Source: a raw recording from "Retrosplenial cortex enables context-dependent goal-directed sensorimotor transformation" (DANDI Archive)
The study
Thirsty head-fixed mice learn to lick for water within 1 s of a 3 ms deflection of one whisker, but only during one of two background noises, which alternate every 20 trials. Licking after a tone is always rewarded. The authors ask how context changes cortical activity between sensation and movement.

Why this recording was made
It is one of many task sessions, not chosen for what it shows. Awake female mouse PB176; left dorsal cortex through the cleared skull, widefield, single cells not resolved. jRGECO1a (line inferred): brighter means more neuronal population calcium, but blood volume also alters brightness. One dF/F panel, each pixel's 25th percentile subtracted, black -2.4% to white +7.1%, no haemodynamic or motion correction. Anterior right, lateral up, midline at the bottom; the top right corner is outside the brain and can flicker. 200 frames, 0-29.85 s, each averaging 15 raw frames (100 Hz), lightly smoothed. Pixels 27.8 µm (unclear whether before or after 2x enlargement). Pink noise (whisker not rewarded); whisker deflections at 2.9, 13.7 and 21.4 s, no lick response to any; other movements not listed. Approximate positions (x from left, y from top, %): whisker S1 (36,42), whisker S2 (34,26), tongue/jaw S1 (61,41), tongue/jaw M1 (74,52), whisker M1/M2 (70,81), retrosplenial (43,90).

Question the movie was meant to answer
Does brightness across the dorsal cortex change around unrewarded whisker deflections or at other times, and if so where and when?

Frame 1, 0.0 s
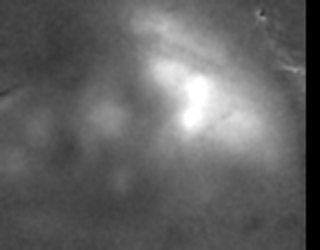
The left dorsal cortex of an awake mouse is already active nearly 3 s before the first whisker deflection, and the activity is concentrated in its mouth-related areas. Two adjoining patches at tongue/jaw S1 reach the top of the display range, so their true peak is hidden, and a broader moderate rise spans tongue/jaw M1. A fainter band lies lateral to S1, possibly secondary somatosensory cortex. Whisker S1 holds only a weak patch, while whisker S2, whisker M1/M2 and retrosplenial cortex stay near baseline.

Normally, a whisker deflection reaches S1 through brainstem and thalamus, then S2 and whisker motor cortex; tongue and jaw areas handle oral sensation and licking. In pink noise the deflection earns nothing, so the test is how far its signal travels when no lick follows.

jRGECO1a brightens as calcium enters firing neurons, so each pixel reports pooled activity of cell bodies and neuropil, altered by blood volume. Coupled oral S1 and M1 activity probably reflects tongue or jaw movement, or touch around the mouth, but no movement record confirms this. A uniform blood or illumination change would not easily produce so area-specific a pattern. The cortex is therefore not at rest before the stimulus.

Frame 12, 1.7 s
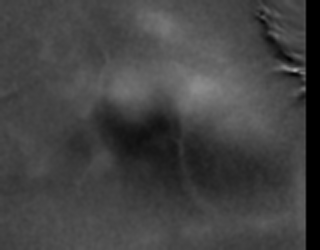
The dorsal cortex shifts its activity between areas without any whisker deflection, so this is ongoing or movement-related activity rather than a response to the stimulus. The oral S1 and M1 burst wanes over 0.3 s, fires again as a single oral S1 focus at 0.45 s, then collapses by 0.6 s. By then a broad moderate rise has appeared medial to whisker S1, probably in limb or trunk somatosensory cortex, with a smaller patch at caudal whisker S1. Retrosplenial cortex dips briefly at its caudal end around 0.9 s. Activity then returns laterally, forming an arc from the whisker S1/S2 border to tongue/jaw S1 by 1.2 to 1.4 s, which narrows to a round whisker S1 focus at 1.5 s.

By 1.7 s this focus has faded, while cortex medial to it, reaching forward between oral and whisker motor areas, drops below baseline. Neurons there probably fell quiet together, perhaps as a movement or spontaneous wave ended. A thin vessel-like line dims less than the tissue, which argues weakly against blood volume alone, though uncorrected motion could also reveal it.

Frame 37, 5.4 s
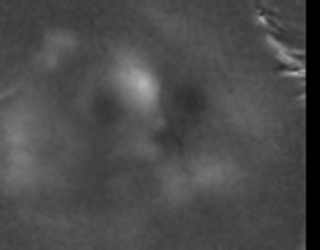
The whisker cortex probably answers the first deflection with a small focal rise, set among larger bursts and silences that the stimulus did not cause. Before it, anterior-lateral whisker S1 saturates at 1.8 s, then oral S1 and M1 sink to the display floor at 2.2 s, with about an eighth of the field there. Oral S1 bursts again at 2.7 s while whisker S1 is low.

At 3.0 s, roughly 0.1 to 0.25 s after the deflection, caudal whisker S1 climbs about 2.5 percentage points as a discrete focus, with a second focus in or near whisker S2. In similar imaging, deflecting one whisker evokes such paired S1 and S2 foci (PMC8285666). By 3.2 to 3.3 s probable limb cortex dominates at about 4% and whisker motor cortex rises slightly. The brain edge also shifts, so touch may have triggered body movement or arousal.

Later activity looks spontaneous or movement-related. Visual cortex rises by 3.6 s, whisker S1 by 3.8 to 4.4 s and limb cortex by 4.5 to 4.8 s, when oral cortex has a second, smaller trough. Oral areas rebound by 5.0 s, and by 5.4 s a focus lies between whisker and oral S1. Falls this rapid probably involve reduced firing as well as blood.

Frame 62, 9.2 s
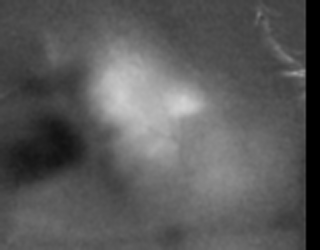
The cortex moves through a sequence of mostly regional bursts, a brief broad silence, and then broad sensorimotor activation, all in the gap between deflections, so no whisker stimulus drives it directly. Oral S1 and M1 activate at 5.6 s and, after a dip, more strongly at 6.0 to 6.2 s. Probable limb or trunk cortex takes over at 6.3 to 6.5 s, reaching about 5%, together with the caudal whisker S1 site active after the deflection at 2.9 s. The brain edge shifts at the same moment, so a body movement is a likely cause, and this pattern evidently does not require touch.

The whisker S1/S2 border fires strongly by 7.4 to 7.5 s, while medial cortex dips, and probable visual cortex is raised by 7.8 to 8.0 s. At 8.6 s an arc joins whisker cortex to oral S1 and M1, but at 8.9 s most of the map falls below baseline.

By 9.2 s whisker, oral, limb and frontal motor areas surge together, perhaps because the face and limbs move together, while visual cortex drops below baseline. Opposite changes in neighbouring areas argue against a uniform blood or illumination shift, though local blood volume may contribute.

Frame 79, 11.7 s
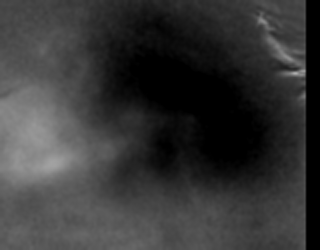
The face sensorimotor cortex bursts, then falls nearly silent, while visual cortex does roughly the reverse, still about 2 s before the next deflection. At 9.6 s oral S1 and adjoining cortex toward whisker S1 saturate the range, tongue/jaw M1 rises moderately, and probable visual cortex is at the floor. By 10.1 s oral cortex has dropped and probable limb cortex is active. Anterior-lateral whisker S1 fires again at 10.8 s, then oral S1 and M1 at 11.1 s; limb cortex dips by 11.3 s while a small oral focus persists.

By 11.7 s oral S1, M1 and neighbouring lateral cortex have sunk to the floor, a trough second so far only to that at 2.2 s, and visual cortex is raised. Whisker motor and retrosplenial cortex stay near baseline.

A bout of facial movement may have ended, withdrawing excitation. Increased blood volume after the bursts could deepen the trough, but oral S1 falls from slightly above baseline to the floor within one 0.15 s sample, suggesting reduced firing. Whether visual cortex is actively inhibited or simply follows another input is unknown.

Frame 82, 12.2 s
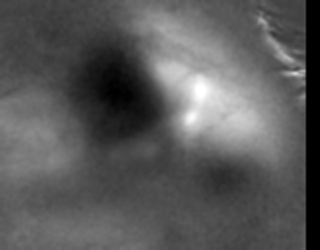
The oral cortex rebounds from silence to a full burst, about 1.5 s before the next deflection, so the whisker stimulus cannot be the cause. Tongue/jaw M1 begins to recover first, by 11.8 s, while much of oral S1 stays at the display floor. Between 12.0 and 12.2 s, oral S1, M1 and a lateral band, possibly S2, rise together. This swing, in oral S1 from near or below the floor to the ceiling, is too fast for blood volume alone and points to synchronous firing. The two foci that saturate in oral S1 lie at the same sites as at 0.0 s, probably because the same mouth representations are re-engaged, perhaps by a new tongue or jaw movement.

Whisker S1 does not join. Its anterior-lateral part was already at the floor and stays there, while small foci at its caudomedial edge at 12.0 s vanish and its centre falls further by 12.2 s. Cortex between oral and whisker motor areas also stays low. Competitive inhibition or withdrawn thalamic drive could explain this split; the movie cannot separate them. Visual cortex barely changes, so its opposition to oral cortex is loose.

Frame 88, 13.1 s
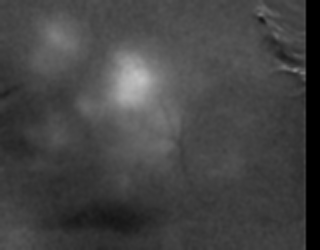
The cortex hands activity from its oral areas to limb and then whisker cortex, all before the 13.7 s deflection, so this sequence is internally generated or movement-related. Oral S1 and M1 hold their burst until 12.3 s, weaken at 12.4 s, when one oral S1 focus stands out, and collapse by 12.6 s. The whisker S1 trough meanwhile extends into medial cortex, which reverses to activity, probably in limb S1, by 12.6 s, alongside retrosplenial and probable visual cortex.

Whisker S1 recovers last: it is still low at 12.6 s but strongly active toward its anterior-lateral edge by 12.9 s, and remains so at 13.1 s. Rebound from inhibition or self-generated whisking could explain this. A caudolateral focus rises from 12.8 s, possibly auditory cortex, though the noise is continuous and no cause is visible.

Retrosplenial cortex falls from clearly active to below baseline by 13.1 s, a fast reversal suggesting reduced firing, with some blood contribution possible. Whisker cortex therefore will not meet the coming deflection from a quiet baseline unless this activity fades.

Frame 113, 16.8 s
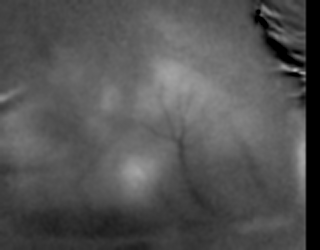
The whisker cortex, then much of the caudal, limb and motor map, activates after the 13.7 s deflection. Anterior-lateral whisker S1 is not the evoked part: it was already strong at 13.5 s, peaks in the sample containing the deflection and then fades. Caudal whisker S1 instead climbs from about 1.5% to 3.3% at 13.8 s and 4.2% at 13.95 s, with probable whisker S2, at the sites that rose after the first deflection. This repeat supports a sensory response.

At 13.95 s limb cortex reaches about 5%, and visual, retrosplenial and whisker motor cortex rise with it, the broadest activation so far. The brain edge jumps from 13.8 s, so movement or arousal set off by the touch probably drives this wave, with some blood or motion contribution. It fades by 14.3 s.

Whisker and oral S1 are low together at 15.0 s. Whisker S1 recovers by 15.3 s and is strong by 15.8 s, as limb cortex dips. From 16.2 to 16.5 s limb cortex again leads a broad rise with an edge shift and no deflection, so such waves also arise unprompted. By 16.8 s activity favours oral S1, M1 and a medial, possibly trunk or hindlimb, focus. Vessels switch from light to dark lines, so brain motion or blood changes probably contribute.

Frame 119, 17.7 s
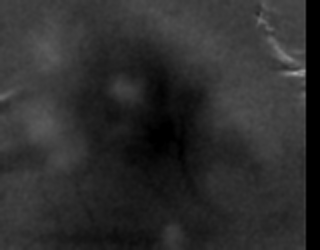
The sensorimotor cortex passes activity rapidly between body-map regions and then falls largely quiet, more than 3 s after the last deflection and well before the next. Oral S1 and the medial, possibly trunk or hindlimb, focus fade as activity appears in central and anterior whisker S1 by 17.1 s. Whisker S1 drops at 17.2 s while probable limb cortex is modestly active, then fires moderately at 17.4 s across its anterior-lateral part as limb cortex falls. By 17.6 s that burst has collapsed to a small remnant and tongue/jaw M1 rises slightly.

Whisker S1 thus fires with no deflection near the anterior-lateral focus seen around 13.7 s, at about half its strength. This fits the view that this part of whisker S1 follows ongoing activity. Self-generated whisking with other face movement could explain the alternation.

By 17.7 s a trough near the floor in probable limb cortex extends into oral S1, and retrosplenial cortex is also low; visual cortex lies near baseline. The rapid local reversals suggest reduced firing, but the broader dimming may include increased blood volume.

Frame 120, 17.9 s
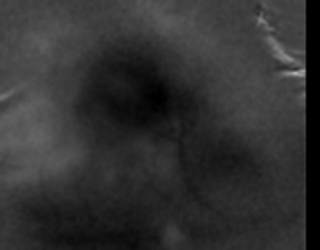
The sensorimotor cortex stays quiet, but the deepest silence moves within about 0.2 s from probable limb cortex to the whisker/oral S1 border. Limb cortex climbs from the display floor to about 1% below baseline, so its neurons are recovering rather than bursting. Whisker S1 meanwhile loses its last anterior-lateral remnant, and the trough now covers much of its lateral part.

Limb cortex was modestly active at 17.2 s and whisker S1 fired at 17.4 s, so each area's trough follows its own activity. Post-burst inhibition or withdrawn thalamic drive could produce this order, though one sequence cannot establish it. Increased blood volume after the bursts may add to the whisker trough, but limb cortex recovers too quickly for blood alone to be a likely explanation.

Visual cortex rises slightly while retrosplenial cortex stays low, so these two caudal areas are separately regulated here. No deflection accompanies any of this.

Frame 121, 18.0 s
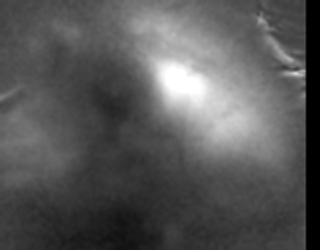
The oral cortex breaks out of the quiet period with a synchronous burst, more than 4 s after the last deflection and over 3 s before the next, so no whisker stimulus triggers it. Within one 0.15 s sample, tongue/jaw S1 goes from below baseline to the display ceiling, tongue/jaw M1 rises strongly, and a fainter band lights up laterally, possibly S2. Their order cannot be resolved, and blood volume changes too slowly to explain the jump.

The burst fills one caudal-lateral patch of oral S1, without the separate medial focus seen at 0.0 and 12.2 s. A different combination of tongue, jaw or lip representations may be recruited, or the burst may be caught at an earlier stage. A mouth movement with its sensory feedback could drive it, but no record confirms one.

Whisker S1 partly recovers yet stays below baseline, repeating the split at 12.2 s. Its silence softens rather than deepens, so this burst gives little evidence that oral cortex suppresses it. Retrosplenial cortex remains low and whisker motor cortex changes little, so the activation is regional, not a general arousal of the cortex.

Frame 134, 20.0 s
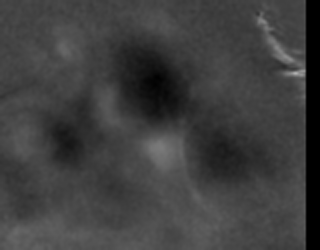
The oral burst grows, breaks up and passes its activity to limb and whisker cortex before much of the sensorimotor map falls quiet, all before the 21.4 s deflection. At 18.2 s saturation spreads medially through oral S1, and it remains strong with M1 at 18.3 s, while visual cortex dips. Limb cortex joins at 18.4 s. By 18.6 s the strongest focus lies in anterior-lateral whisker S1, but at 18.8 s oral S1 and M1 fire again together with the whisker/oral S1 border, where activity persists at 18.9 s. The handover is therefore repeated, not a single spread. Retrosplenial cortex recovers from its dip. At 19.5 to 19.7 s a moderate band joins oral S1 and M1 to medial, probably limb, cortex, perhaps as face and limbs move together.

By 20.0 s three separate troughs have formed: near the floor at the whisker/oral S1 border, medial to tongue/jaw M1, and caudally, probably in parietal or visual cortex. Only a small limb focus and a faint whisker S1 strip remain. The deepest trough overlaps cortex active at 18.9 s, so delayed blood inflow could contribute, but the fall within 0.3 s probably also reflects reduced firing. A vessel stands out beside the motor trough, so motion or blood changes may contribute there.

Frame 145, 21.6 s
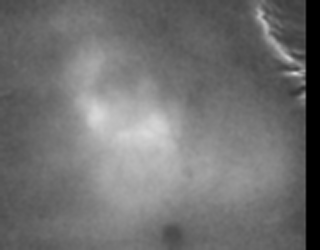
The whisker S1 cortex is already climbing when the 21.4 s deflection arrives and climbs further afterwards, before activity spans much of the sensorimotor map. At 20.3 s quiet dominates, apart from a brief focus between whisker and oral S1 and weak caudal activity. Limb, retrosplenial and whisker motor cortex recover by 20.6 to 20.7 s and caudal whisker S1 is modestly active, without any deflection.

Caudal whisker S1 reaches about 3.3% at 21.15 s, 4.7% in the sample containing the deflection and 5.4% by 21.6 s, while probable whisker S2 rises too. These sites also rose after the deflections at 2.9 and 13.7 s, so a sensory contribution is likely here, though its size cannot be separated from the earlier climb.

Oral S1 stays low until 21.3 s, then climbs above baseline by 21.6 s as limb cortex nears 5% and frontal motor areas, including whisker motor cortex, rise moderately. All three deflections have now been followed within about 0.3 s by such a limb and motor rise, each with a shift of the brain edge soon after. Touch-triggered body movement or arousal would explain this, with whisker S1 output perhaps helping to recruit motor cortex. Blood or motion may add to the diffuse component, less easily to the sharp foci.

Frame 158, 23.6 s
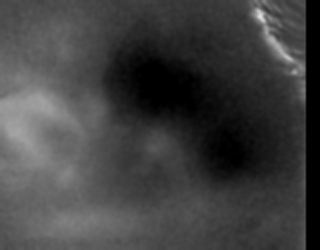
The whisker, limb and then oral cortex stay active for about a second after the 21.4 s deflection, before a run of separate bursts and a collapse. Frontal motor cortex loses part of its rise by 21.9 s, while whisker S1, limb and probable visual cortex stay active. The brain edge is strongly displaced until about 22.2 s, when activity peaks from whisker S1 across to oral S1. This is too late for a direct volley and more consistent with movement or arousal, possibly prompted by the touch.

At 22.8 s anterior-lateral whisker S1 alone bursts to saturation, near the focus active around 13.7 s, and it has weakened by 22.9 s with oral and limb cortex low. Oral S1 and the whisker/oral border fire at 23.1 s, then probable limb cortex at 23.3 s as whisker S1 dips. Successive whisker, mouth and limb movements could produce this order.

By 23.6 s limb cortex keeps a faint remnant, while the whisker/oral S1 border and tongue/jaw M1 reach the floor. Oral S1 falls there within one 0.15 s sample, suggesting reduced firing, perhaps post-burst inhibition or withdrawn drive. Visual cortex remains raised, again loosely opposing oral cortex, so the silence is regional.

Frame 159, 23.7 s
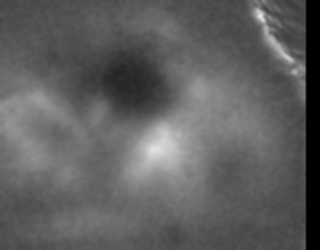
The limb cortex fires again and the oral cortex comes out of its silence within one 0.15 s sample, about 2.3 s after the last deflection and therefore too late to be a direct whisker response. The burst rebuilds around the faint remnant left at 23.6 s, as if the same probable limb S1 circuit were re-engaged. Two limb bursts about 0.4 s apart could reflect repeated limb movements, but no record confirms this.

Tongue/jaw S1 and M1 rise from at or near the floor to moderately above baseline, without the paired saturated foci of earlier oral bursts, so the mouth circuit seems only partly recruited, perhaps through shared movement or arousal. Anterior-lateral whisker S1 recovers least, leaving a smaller, shallower trough where activity was strong at 22.8 s. Visual cortex weakens slightly.

So rapid a recovery fits resumed firing and leaves delayed blood inflow only a small part in the oral and motor troughs; it may still contribute to the lingering whisker trough.

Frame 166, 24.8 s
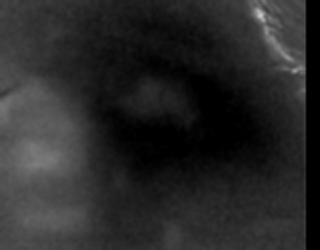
The face sensorimotor cortex runs through one more burst, about 2.5 s after the last deflection, then falls into a broad silence. The limb burst fades by 23.9 s as anterior-lateral whisker S1 jumps from its trough almost to the ceiling. So fast a reversal points to renewed firing rather than clearing of blood.

Activity extends forward to oral S1 by 24.0 s and is strongest there at 24.2 to 24.3 s, with tongue/jaw M1 strengthening alongside. Spread through cortical connections or successive whisker and mouth movements could produce this order.

Most of the burst collapses between 24.3 and 24.4 s, pointing to reduced firing. A weak oral S1 remnant persists to 24.6 s, but by 24.8 s oral S1, M1 and probable limb cortex reach the floor, while visual cortex is raised again. This silence extends about as widely as that at 2.2 s, though less of it reaches the floor. Delayed blood inflow could deepen this second, broader darkening.

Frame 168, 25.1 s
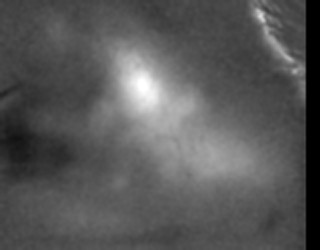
The face sensorimotor cortex escapes its broad silence with a new burst centred on anterior-lateral whisker S1, about 3.5 s after the last deflection and therefore not a direct response to it. This area was slightly less suppressed than its surroundings at 24.8 s. By 24.9 s it is strongly active, with a lobe reaching oral S1, and by 25.1 s its core saturates and the oral lobe strengthens with it, roughly doubling. Frontal cortex between tongue/jaw M1 and whisker motor cortex joins weakly at 24.9 s, then strengthens into a band continuous with S1. Self-generated whisking with face movement, or S1 drive to motor cortex, could explain this.

Lateral oral S1 and tongue/jaw M1 lag, still low at 24.9 s. Probable limb cortex recovers more slowly too, and visual cortex stays raised at 24.9 s before part of it falls below baseline. Its opposition to the face areas thus lags here, which fits shifting drive better than instant mutual suppression.

Much of the trough lifts within 0.15 s, so delayed blood inflow probably contributed little to it.

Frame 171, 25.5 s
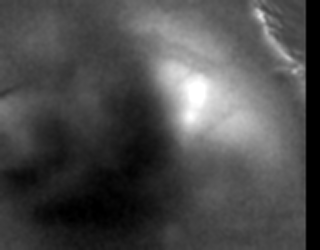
The face cortex hands its burst from whisker S1 to oral S1, as it did from 23.9 to 24.3 s, so this order has now recurred after about 1.2 s. By 25.2 s the whisker focus has collapsed, while oral S1, tongue/jaw M1 and a lateral band, possibly S2, are active. By 25.4 s oral S1 saturates across most of its core, and by 25.5 s it has contracted to two saturated foci. Successive whisker and mouth movements could produce this sequence, as could cortical spread; no deflection occurs.

Whisker S1 and probable limb cortex are already low by 25.2 to 25.4 s, but the deep silence comes only by 25.5 s, extending through caudomedial cortex toward retrosplenial. This lag fits inhibition recruited by the oral burst, or withdrawn thalamic drive. However, whisker S1 softened during the 18.0 s burst, so the coupling is not fixed. The 0.15 s fall suggests reduced firing, with blood or motion possibly adding to its breadth.

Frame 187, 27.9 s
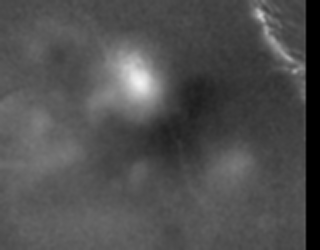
The face cortex now fires its whisker and oral areas both together and in turn, 4 to 6.5 s after the last deflection, so the whisker-to-oral order is not a fixed one-way spread. After the 25.5 s oral burst, whisker S1 joins while oral S1 is still active, and at 25.8 s both saturate together in the largest saturated area so far. Oral S1 weakens at 25.9 s, leaving whisker S1 dominant, then fires again at 26.1 s. By this time the deep caudomedial silence has lifted and visual cortex is raised. By 26.3 to 26.4 s only weak, diffuse activity remains, largely medial.

Oral S1, tongue/jaw M1 and the lateral band rise from 26.6 s and burst at 27.0 to 27.2 s. They drop almost to baseline at 27.3 s, and oral S1 fires again with a smaller M1 rise at 27.5 s. Repeats this close would suit rhythmic mouth movement, though none is recorded. Whisker S1 stays near baseline, so oral bursts need not silence it.

By 27.9 s oral S1 has fallen to a trough reaching probable limb cortex, while the anterior-lateral whisker focus returns alongside a moderate frontal motor patch. Combined and successive whisker and mouth movements could explain this, as could rebound after inhibition; the regional pattern argues against blood volume alone.

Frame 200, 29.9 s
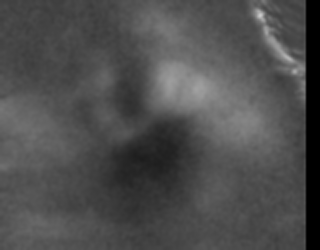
The face cortex closes the recording as it began, with oral S1 and M1 active together, though now only modestly and with no whisker deflection for over 8 s. First, anterior-lateral whisker S1 saturates at 28.2 s while oral cortex recovers from a trough, and limb, retrosplenial and frontal motor cortex rise with it to 28.4 s. The brain edge shifts sharply, so body movement or arousal probably drives this broad wave. It resembles the limb and motor rise after each deflection, showing that touch is not required for one.

By 28.5 s the burst has collapsed, leaving moderate, mainly limb activity. Oral S1 and M1 rise modestly at 28.8 to 29.0 s, then sink to the floor by 29.3 to 29.4 s while central whisker S1 and a limb focus are active. A small oral S1 focus re-emerges at 29.6 s, but the region falls to the floor again at 29.7 s before oral S1, M1 and lateral cortex recover together by 29.9 s and limb cortex stays low.

These reversals suggest changing firing, with some blood contribution possible. Unlike the rises after deflections, the 28.2 s burst peaks in anterior-lateral rather than caudal whisker S1, which leaves the caudal site the better candidate for touch.

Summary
The dorsal cortex represents body parts in separate but connected areas, whose pooled firing jRGECO1a reports together with some blood-volume signal. In this awake mouse the map never rested. Tongue/jaw S1 and M1 burst together at 0.0, 2.7, 6.0, 12.2, 18.0, 24.2, 25.4 and 27.2 s, often with a lateral band, possibly S2. Anterior-lateral whisker S1 fired strongly at 1.8, 7.5, 10.8, 13.7, 22.8, 23.9, 25.1, 25.8 and 28.2 s, and probable limb cortex at 6.4, 16.4 and 23.7 s and after each deflection. Broad troughs came in between, chiefly at 2.2, 11.7, 24.8 and 29.7 s. Oral S1 changed by up to 7.8 percentage points in one 0.15 s sample; in a calcium-insensitive tdTomato recording from another mouse its largest step was 0.7, so most of these swings are probably firing. Limb activity was higher when the brain edge shifted, averaging 2.4% against 0.9%, which suggests body movement. Successive mouth, whisker and limb movements probably drive much of the pattern, but no movement record confirms this.

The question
Yes: brightness changes throughout, and some of the change is probably tied to the whisker deflections. After all three, caudal whisker S1 and a spot in or near whisker S2 rose within about 0.1 to 0.3 s, matching the paired foci known for single-whisker deflection (PMC8285666). By about 0.3 s limb cortex reached 4 to 5% and whisker motor cortex rose, with a shift of the brain edge soon after; at 13.95 s this was the broadest activation of the movie. Random triplets of times rarely (0.2% or less) gave rises as large in caudal whisker S1, limb or whisker motor cortex, although the caudal site was chosen after seeing the data. The sensory part is clearest at 2.9 and 13.7 s; at 21.4 s the climb had already begun. The later wave may be movement or arousal set off by touch even though the mouse did not lick. Similar waves occurred without deflection at 6.4, 16.4, 20.6 and 28.2 s, and anterior-lateral whisker S1 bursts showed no consistent link to deflections. With three trials and no rewarded context here, the response is likely rather than proven, and its dependence on context is untested.

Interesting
1. A deflection that earns nothing and evokes no lick still seems to be followed by a limb and motor wave. In another session of this mouse, an unrewarded deflection without licking was followed by the same caudal whisker S1 rise and a larger limb rise. Moderately sure; test with body video, trials sorted by movement, and no-stimulus trials.

2. Oral bursts differ in their internal pattern. Two foci lie at the same sites at 0.0, 12.2 and 25.5 s, but at 18.0 s one caudal-lateral patch fires first and saturation spreads medially within 0.15 s. Tongue, jaw and lip representations may be recruited in different combinations or sequences. Difference clear, meaning uncertain; test with orofacial video and touch mapping.

3. Neighbouring areas sometimes oppose each other, as when whisker S1 is near the floor during the 12.2 s oral burst, but not as a rule: the two saturate together at 25.8 s, and over the movie they correlate weakly and positively (r about 0.4). Changing shared drive therefore fits better than fixed mutual suppression. Visual cortex opposes oral cortex only loosely (r about -0.2). Low confidence in mechanism; test with haemodynamic correction, interneuron imaging and local silencing.

